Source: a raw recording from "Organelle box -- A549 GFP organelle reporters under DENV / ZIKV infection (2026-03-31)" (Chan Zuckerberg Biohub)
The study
Live A549 human lung adenocarcinoma cells, each well carrying one GFP-tagged organelle marker, are imaged in 3D every 6 h on a spinning-disk confocal, either uninfected (two replicate wells) or infected with Dengue or Zika virus.

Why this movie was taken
It is one field of many in a survey of organelles and cell shape under infection, not chosen for what it shows. This is Zika-infected well D3; nine fields were filmed in this condition with this marker. Left: GFP-tagged EEA1 (early endosomes), maximum projection that may not span the cells' whole depth, gamma 0.7, brightest parts may saturate. Right: label-free phase of the same field, one plane. Scale 0.352 µm per pixel, each panel about 210 µm wide. Only 4 frames, at 0, 6, 12 and 18 h after the first; filming began a few hours after virus was added, exact time and dose not given. No channel shows which cells are infected. Cells can move, divide or detach unseen between frames. Contrast is fixed; bleaching, drift and focus are uncorrected.

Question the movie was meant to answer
Do the EEA1 signal and the cells' number, shape and arrangement change over 18 h in the Zika condition, and if so, how?

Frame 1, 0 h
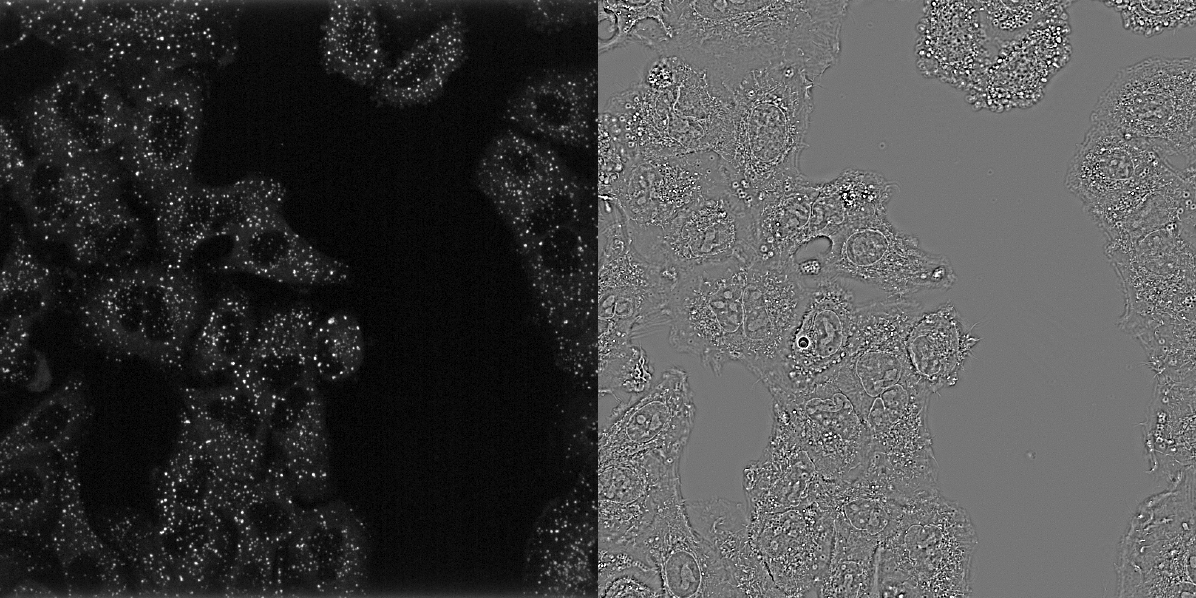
These A549 cells are lung epithelial cells taking up membrane and cargo by endocytosis, and GFP-EEA1 marks where that cargo first arrives. EEA1 cycles between cytosol and early endosomes, where it binds Rab5 and the lipid PI3P and tethers vesicles so they can fuse. That explains the two pools here: discrete puncta throughout the cytoplasm over a faint cytosolic haze, with nuclei largely excluded. In other work, Zika virus passes through EEA1-positive endosomes within minutes and fuses from acidified late endosomes (in Vero cells, PMC6500006), then replicates on remodelled ER, so the survey asks whether the early endosomes and cell layer change as infection proceeds.

At this point the endosomal system looks dispersed and intact. Most cells carry many small, separate puncta, with no widespread clustering or swelling, although one compact cell at the edge of the main sheet has larger, brighter ones. A small crescent-shaped body has diffuse GFP without clear puncta; it may be a cell fragment or an unhealthy cell. The cells are mostly flat and joined in sheets separated by open substrate, with free edges available for spreading. An isolated group, and a cell above the right-hand sheet, are covered in refractile beads. The beads scallop the group's margin and GFP haze follows the scallops, so they are probably surface blebs, where membrane bulges off a contracting actomyosin cortex, rather than internal granules. The group's EEA1 puncta and dark nuclei remain, and nothing identifies it as infected. Virus was added hours ago, so this is not a pre-infection baseline.

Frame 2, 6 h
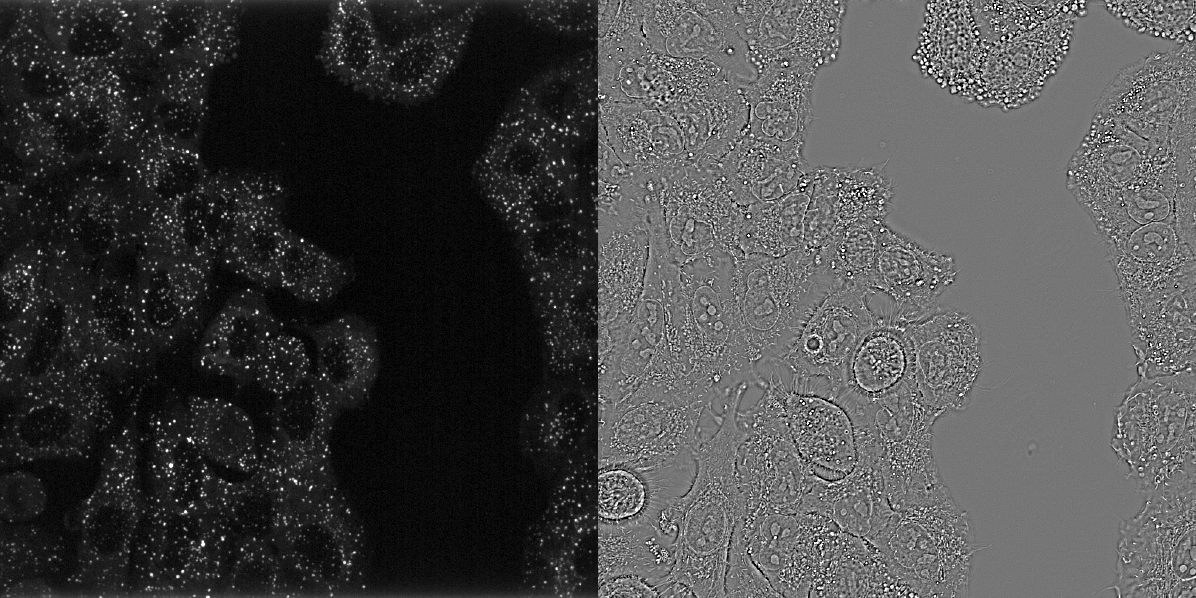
The cell layer is rearranging while its early endosomes stay largely dispersed. Cells in the left-hand sheet have moved or spread into much of the open substrate that indented it, probably by lamellipodial crawling from its free edges. Along the wide gap the filling is also local. The protruding parts of the left margin stay within about 1 to 2 µm, but its notch fills by up to roughly 12 µm, and on the opposite side a cell has pushed about 5 to 13 µm out of a recess in the right-hand sheet. Cells are advancing mainly where the edge is concave.

Three cells within the left sheet have rounded up, and a fourth, cut off by the lower edge of the field, already looked round at 0 h. Fine radial retraction fibres, left attached as a cell rounds, fringe all three. The two most spherical cells are the best mitotic candidates: neither shows a nuclear outline, and GFP-EEA1 reaches across their centres. The oval cell also has haze without a dark nucleus, with its puncta mainly toward the rim. This fits nuclear-envelope breakdown, although cytoplasm above a nucleus could mimic it in projection. No division is visible.

EEA1 puncta remain separate in most cells. The cell now at the compact edge cell's position is flatter, with puncta about half as bright on the display, so the earlier enlargement may have been transient, if it is the same cell. The beaded group remains attached with punctate EEA1 and visible nuclei, arguing against rapid collapse. None of this identifies a Zika effect.

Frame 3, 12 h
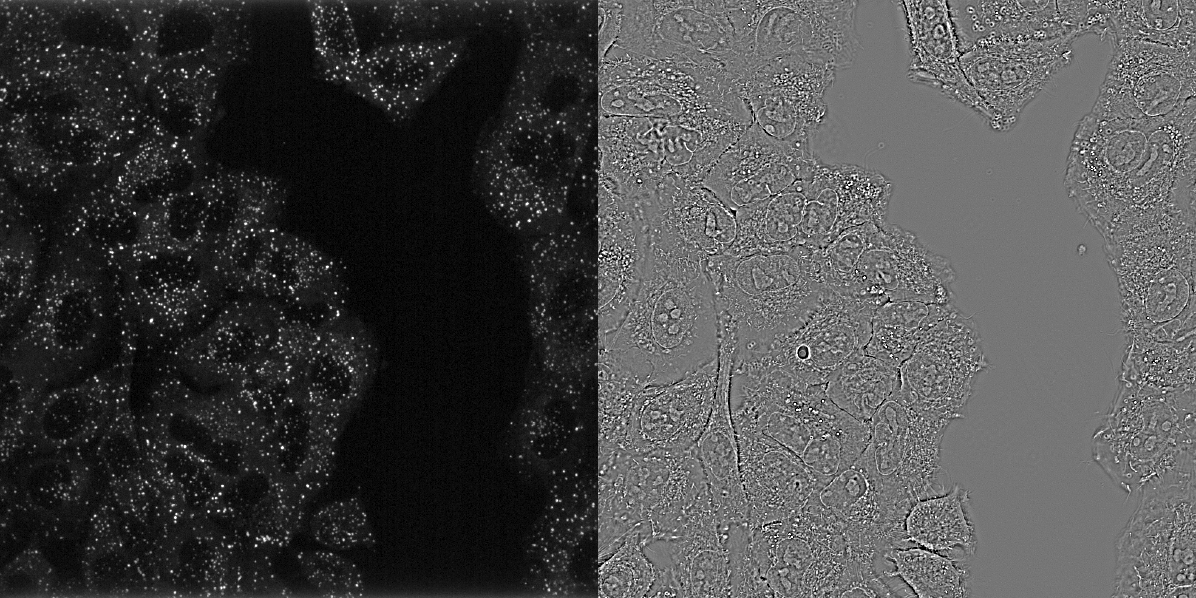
The sheet is re-forming as its rounded cells give way to flat ones. The three round bodies are gone, with flat, joined cells where the two central ones sat. Two tightly apposed nuclei near the former oval cell, and small adjoining cells near the other, could be daughters re-spreading after mitosis. This strengthens the mitotic reading, but no division was caught, neighbours could have filled the spaces, and the apposed nuclei show no border between them, so they could also belong to one binucleate cell.

The cleft that split the left sheet's gap-facing edge has closed, leaving a smoother, outward-curving margin. The gap's other edges moved less, with advances of about 5 to 7 µm in remaining hollows on both sides.

Angular, spread cells with clear nuclei now occupy the beaded group's area and contact the right-hand sheet. Two of them match the earlier cells in position, so the blebbing was probably reversible. A few beads remain along their borders. At the left sheet's lower free edge, two compact, granular cells with sharp borders and trailing fibres have replaced flatter cytoplasm, through either retraction or recent division.

EEA1 puncta stay separate. Some cells concentrate them beside the nucleus, perhaps through microtubule transport, but there is no sheet-wide clustering or swelling, and no evident Zika-specific change.

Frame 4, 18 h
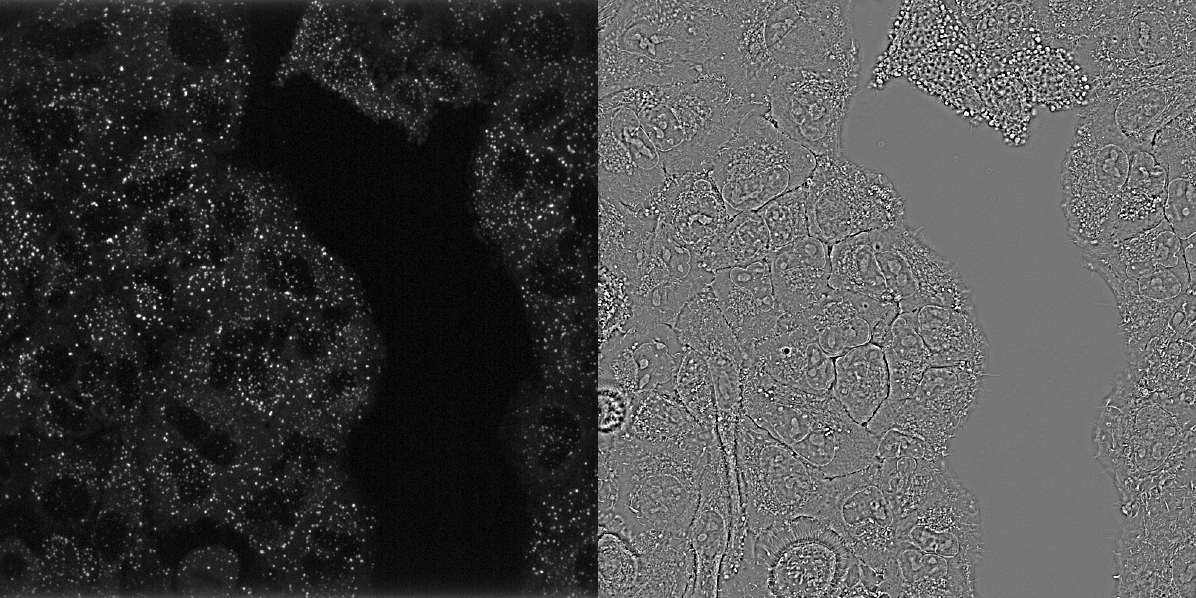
The sheet keeps filling in, probably partly by division, while one cluster blebs again. The cells bordering the top of the gap are once more covered in refractile beads with scalloped margins, so the 12 h smoothing was not lasting, if these are the same cells. Two small cells now stand where one angular cell did, so division is possible, since cells also bleb around mitosis. Their GFP-EEA1 puncta are as numerous per area but roughly a third lower in displayed contrast than at 12 h, over a haze about a fifth stronger. Some EEA1 may be leaving endosome membranes, or the cells may be thicker. In other cells, late Zika infection causes ER-derived vacuoles (PMC6971992), but beads bulging from the margin fit surface blebs better, and uninfected wells of this survey contain similarly beaded cells.

New round cells have appeared in the left sheet. The one at its lower border has a radial fringe resembling retraction fibres and a diffuse EEA1 disc, consistent with mitosis. The two compact cells at the lower free edge have given way to flat cytoplasm with two adjacent nuclei, so that shape was temporary. The paired nuclei near the 6 h oval cell's site still share one outline. Small cells now pack the sheet's centre, probably through division, and the wide gap narrows by about a tenth but remains open.

Elsewhere, EEA1 endosomes stay separate and dispersed. Their density, about 60 to 63 puncta per 1000 µm² of cell area, and their brightness hardly change over 18 h, showing no field-wide remodelling.

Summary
These A549 cells sort internalised cargo through early endosomes, where EEA1 tethers vesicles for fusion. GFP-EEA1 therefore marks discrete puncta over a cytosolic pool. At 0 h, flat cells formed sheets with numerous dispersed endosomes, beside an isolated group covered in beads that are probably surface blebs. By 6 h, cells in the left sheet had filled most of its indentation, a cell had pushed out of a recess in the right sheet, and three cells had rounded with retraction fibres, probably some for mitosis. By 12 h those round cells were gone; flat cells, including possible daughters, occupied the central sites, and the cleft in the left sheet's edge had closed. Angular, smoother cells now stood where the beaded group had been and contacted the right-hand sheet. By 18 h smaller cells packed the left sheet's centre and new round cells had appeared, one with a fringe resembling retraction fibres. The cells at the top of the gap were beaded again, with dimmer EEA1 puncta over a slightly stronger haze. Elsewhere endosomes stayed separate throughout. The wide gap lost roughly a fifth of its area but remained open.

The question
Partly answered. EEA1 organisation changes little across the field: puncta stay dispersed, at about 60 to 63 per 1000 µm² of cell area with steady brightness, without general clustering or swelling. Three uninfected fields of the survey are similarly steady, at about 54 to 71. The local exception is the group at the top of the gap at 18 h. The cells do rearrange: they fill the indentation and other hollows (0 to 12 h), round transiently (6 h, 18 h), and crowd the left sheet (18 h). Cell cover rises from about 66% to 79%; the uninfected fields gain 21 to 26 percentage points, from different starting densities. A rough count by eye of nuclei and round cells in the left sheet gives about 30 at 0 h and 40 at 18 h, although cells may have moved in and no division was caught. Shape changes strongly only in round or compact cells and the beaded group, and beaded and round cells also occur in uninfected wells. Nothing here can be attributed to Zika: no channel shows infection, and one Zika field cannot exclude small differences. In other A549 work at high dose, Zika-induced rounding was detected only from about 24 h after infection (PMC9431523), so this series may end before or near its onset.

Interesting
1. Blebbing and EEA1 pattern seem separable. The group at the top of the gap was beaded at 0 and 6 h with bright puncta, smoother at 12 h, then beaded at 18 h with dimmer puncta and slightly more haze. This could mean episodes of cortical contraction, with partial EEA1 release only in the last, or cell division, replacement and thickening. I am fairly confident that the beads are blebs and that they are not specific to infection, since uninfected wells show them; confidence in EEA1 release is low. Frequent imaging with membrane, PI3P, viability and viral-antigen markers would test it.

2. Rounded cells differ in EEA1. At 6 h the one at the left edge has few, faint puncta, and the fringed cell at 18 h is largely diffuse. The oval cell keeps moderate puncta toward its rim, and the central round cell, despite equally clear retraction fibres, keeps many bright ones. EEA1 binding may vary with mitotic stage, the projection may sample different depths, or some cells may not be mitotic. Confidence is low to moderate. Add a chromatin marker and image every few minutes in 3D.

3. The left sheet becomes crowded while its protruding edges barely advance. Its count rises by about a third but its area by only about 14%, and edge advance is concentrated in hollows. Division may outpace edge migration, perhaps because junctions and edge tension favour filling concave sites. I am fairly sure of the pattern, not the cause. Track nuclei and block proliferation, including in uninfected wells.

